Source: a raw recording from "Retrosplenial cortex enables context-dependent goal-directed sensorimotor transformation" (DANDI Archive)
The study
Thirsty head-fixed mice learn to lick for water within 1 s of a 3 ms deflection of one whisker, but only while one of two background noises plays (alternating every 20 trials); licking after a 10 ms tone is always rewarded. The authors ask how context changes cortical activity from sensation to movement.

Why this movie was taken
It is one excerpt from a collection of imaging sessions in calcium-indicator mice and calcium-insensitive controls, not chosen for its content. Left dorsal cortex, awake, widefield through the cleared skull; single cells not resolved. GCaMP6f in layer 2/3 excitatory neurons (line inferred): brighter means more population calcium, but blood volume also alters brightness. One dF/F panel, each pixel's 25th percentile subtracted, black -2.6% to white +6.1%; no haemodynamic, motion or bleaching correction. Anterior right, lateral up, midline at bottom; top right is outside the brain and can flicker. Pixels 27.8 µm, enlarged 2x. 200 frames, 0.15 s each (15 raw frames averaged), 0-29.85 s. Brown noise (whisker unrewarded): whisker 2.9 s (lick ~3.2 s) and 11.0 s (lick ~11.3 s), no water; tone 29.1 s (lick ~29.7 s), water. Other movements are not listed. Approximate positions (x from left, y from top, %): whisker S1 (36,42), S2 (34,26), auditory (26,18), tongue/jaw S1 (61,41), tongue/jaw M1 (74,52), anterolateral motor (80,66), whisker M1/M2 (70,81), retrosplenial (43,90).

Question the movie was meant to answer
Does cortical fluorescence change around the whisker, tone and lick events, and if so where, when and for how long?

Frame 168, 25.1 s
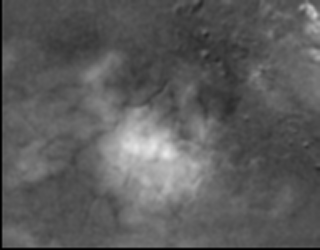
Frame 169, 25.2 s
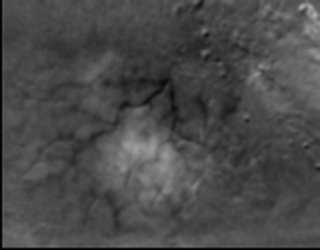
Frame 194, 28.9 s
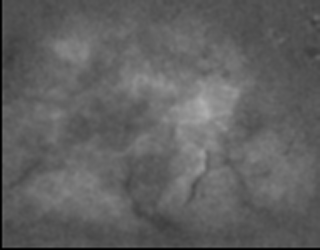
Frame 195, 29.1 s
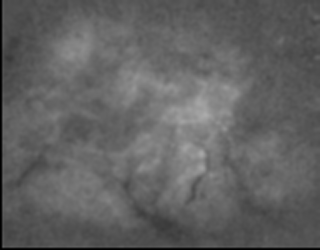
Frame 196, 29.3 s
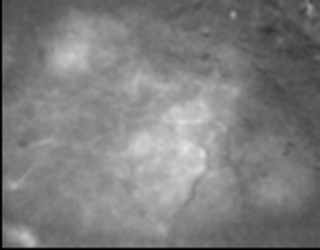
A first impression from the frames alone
The blood response to the long movement is dominated by vessels and lasts longer, while both lick surges darken tissue and vessels together. Seen: at 4.8 and 12.8 s tissue and vessels darken together across central cortex and mostly clear within about 1-1.5 s. From 25.2 s the pial branches turn sharply dark, and they stay dark through 27.2 s with remnants at 28.1 s, while at 26.4 s the tissue between them is near or above baseline. Lateral tissue darkens briefly at 25.5 s and has recovered by 26.4 s, with the vessels still black. So tissue and surface blood signals separate in recovery as well as at onset. Inference: sustained firing may lift tissue brightness against absorption, surface arteries may stay dilated under arousal while capillary volume normalises, or the darkened vessels may be draining veins. Displacement is strong here and sharpens vessel edges, so it is a serious alternative.

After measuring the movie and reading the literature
Surface vessels darken strongly during a long movement
During one movement lasting a few seconds, branching vessels on this mouse's brain surface turned dark while the tissue between them stayed near normal brightness, whereas after two short licking bouts both darkened; blood blocking light explains the vessels, and nerve-cell calcium light probably, but not provably, hides the tissue part.

Not tested, first: a single-wavelength movie cannot separate calcium from blood; there is one long movement here, one usable calcium-insensitive bout, and no movement video.

Blood absorbs the blue light that excites GCaMP and the green light it emits. A widened surface artery appears as a dark branch; blood in fine vessels appears as a diffuse shadow. Both occur here, in different proportions.

After each of two lick bouts the central cortex darkens by about 2% and clears in little over a second. Vessel contrast also deepens, by about 0.85%; display clipping hides part of it. During the one long movement the branches reach about -1.9% relative to their neighbours for about 2.5 s while the tissue stays near zero, rising above it at 26.4 s. The tissue/vessel ratio is 1.25-2.0 for the licks and about zero for the movement. The observation holds, but the movement itself also lasted longer.

In-plane shift is not the cause: the darkening is symmetric across the vessels and shift terms explain at most 5% of fine-scale variance. Counting the other GCaMP clips, dark vessels over bright tissue occur in 5 events in 3 mice. Only 3 of these 5 have clear evidence of a long movement, so I claim no rule about duration.

The branches converge on a lateral trunk while midline vessels brighten. By anatomy (inference) the tree is arterial; the midline brightening resembles the known early fall of blood in large veins at locomotion onset.

Why the tissue stays bright is inferred. For calcium masking: in 3 of 3 GCaMP clips tested the brightest tissue later became darker than the rest, and in the GFP mouse PB193 tissue was dark for about 2 s of its long bout. Against: those windows were chosen after viewing, earlier windows gave weak or null correlations, and PB193's vessels darkened before its tissue and outlasted it. Separation at onset and in recovery therefore needs no calcium; only the sustained bright tissue in mid-movement does. I give calcium masking 0.55 and a purely vascular separation 0.25.

Averaging and percentile subtraction could not draw a vessel tree lasting seconds, though excerpting limits the sample. The parts of the paper I read report no haemodynamic correction and no vessels. The nearest result, in blood-volume imaging, already ties pial arterial blood to locomotion amount, and separable artery and capillary time courses are established. This is a clear example of known contamination, useful as a warning, not a new phenomenon.

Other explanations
1. Surface arteries and capillary blood truly separate in time, without calcium: 0.25 as the main cause of bright tissue. FOR: PB193 vessel lead and tail. AGAINST: PB193 tissue dark mid-bout; brightest tissue later darkest in 3 of 3 GCaMP clips.
2. Movement-related fluorescence increase (shared jumps, venous emptying, tissue displacement in depth): 0.1. FOR: about 1% jumps shared by V and T; GFP tissue also brightens at movement onset (+1.4% mean at frame 132). AGAINST: brightness in GCaMP clips is focal over limb cortex.
3. In-plane displacement: 0.05. Gradient terms 0-5%.
4. Draining veins: 0.05. Lateral convergence, fast onset, midline vessels brighten; arterial identity is by anatomy only.
5. Clipping/display: 0.05. It exaggerates the lick likeness, but unclipped frames and pixels keep the difference.
PROCESSING: averaging 15 frames cannot make a 2.5 s vessel-shaped signal but blurs sub-0.15 s order and motion. Subtracting each pixel's 25th percentile shifts V and T by constants (d is re-based for this). Excerpting limits it to one long movement, and cuts RD042's and the last RD039 event.

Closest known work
Nearest: PMC11931294 (opened, passages): locomotion raises HbT in all compartments, driven by pial arteries and scaling with locomotion amount, after an early HbT fall in large draining and meningeal veins. Same: larger arterial-type signal with a longer movement, midline brightening at onset. Differs: reflectance spectroscopy, no fluorescence. Left as new: only that in uncorrected GCaMP the tissue/vessel ratio flips between 2 lick surges and 1 long movement of one clip.
PMC8802326 (opened, passages): brief twitches drive blood volume; growth with duration is largely venous, arteries peak within a few seconds. Partly against reading a duration effect in arteries.
PMC5003860 (opened, passages): haemodynamic cross-talk in widefield GCaMP; arteries and blurred capillary background have separable time courses, known physics for rival 1.
PMC12119086 (opened, passages): GFP changes with locomotion from vessel occlusion, mostly two-photon.
PMC9780254 (opened, passages): arteriole dilation progresses with sustained sensory stimulation; two-photon.
PMC7556878, PMC8270975, PMC7481125: search abstracts only.

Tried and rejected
First script failed on a missing module and was rerun. First spatial tests of calcium masking were weak or null; a later test with windows moved after viewing the frames was positive; both are reported. PB201 masks fall on shift-sharpened or vein-like vessels in every version, so it is not counted. PB193's first mask caught midline veins; two redrawn masks gave d -0.74 and -0.85. Registration impossible on dF/F; gradient regression used instead. The 19.95 s dip was too small to use. Movement length is a jitter proxy and fails in RD055, so no dose relation with duration is claimed.

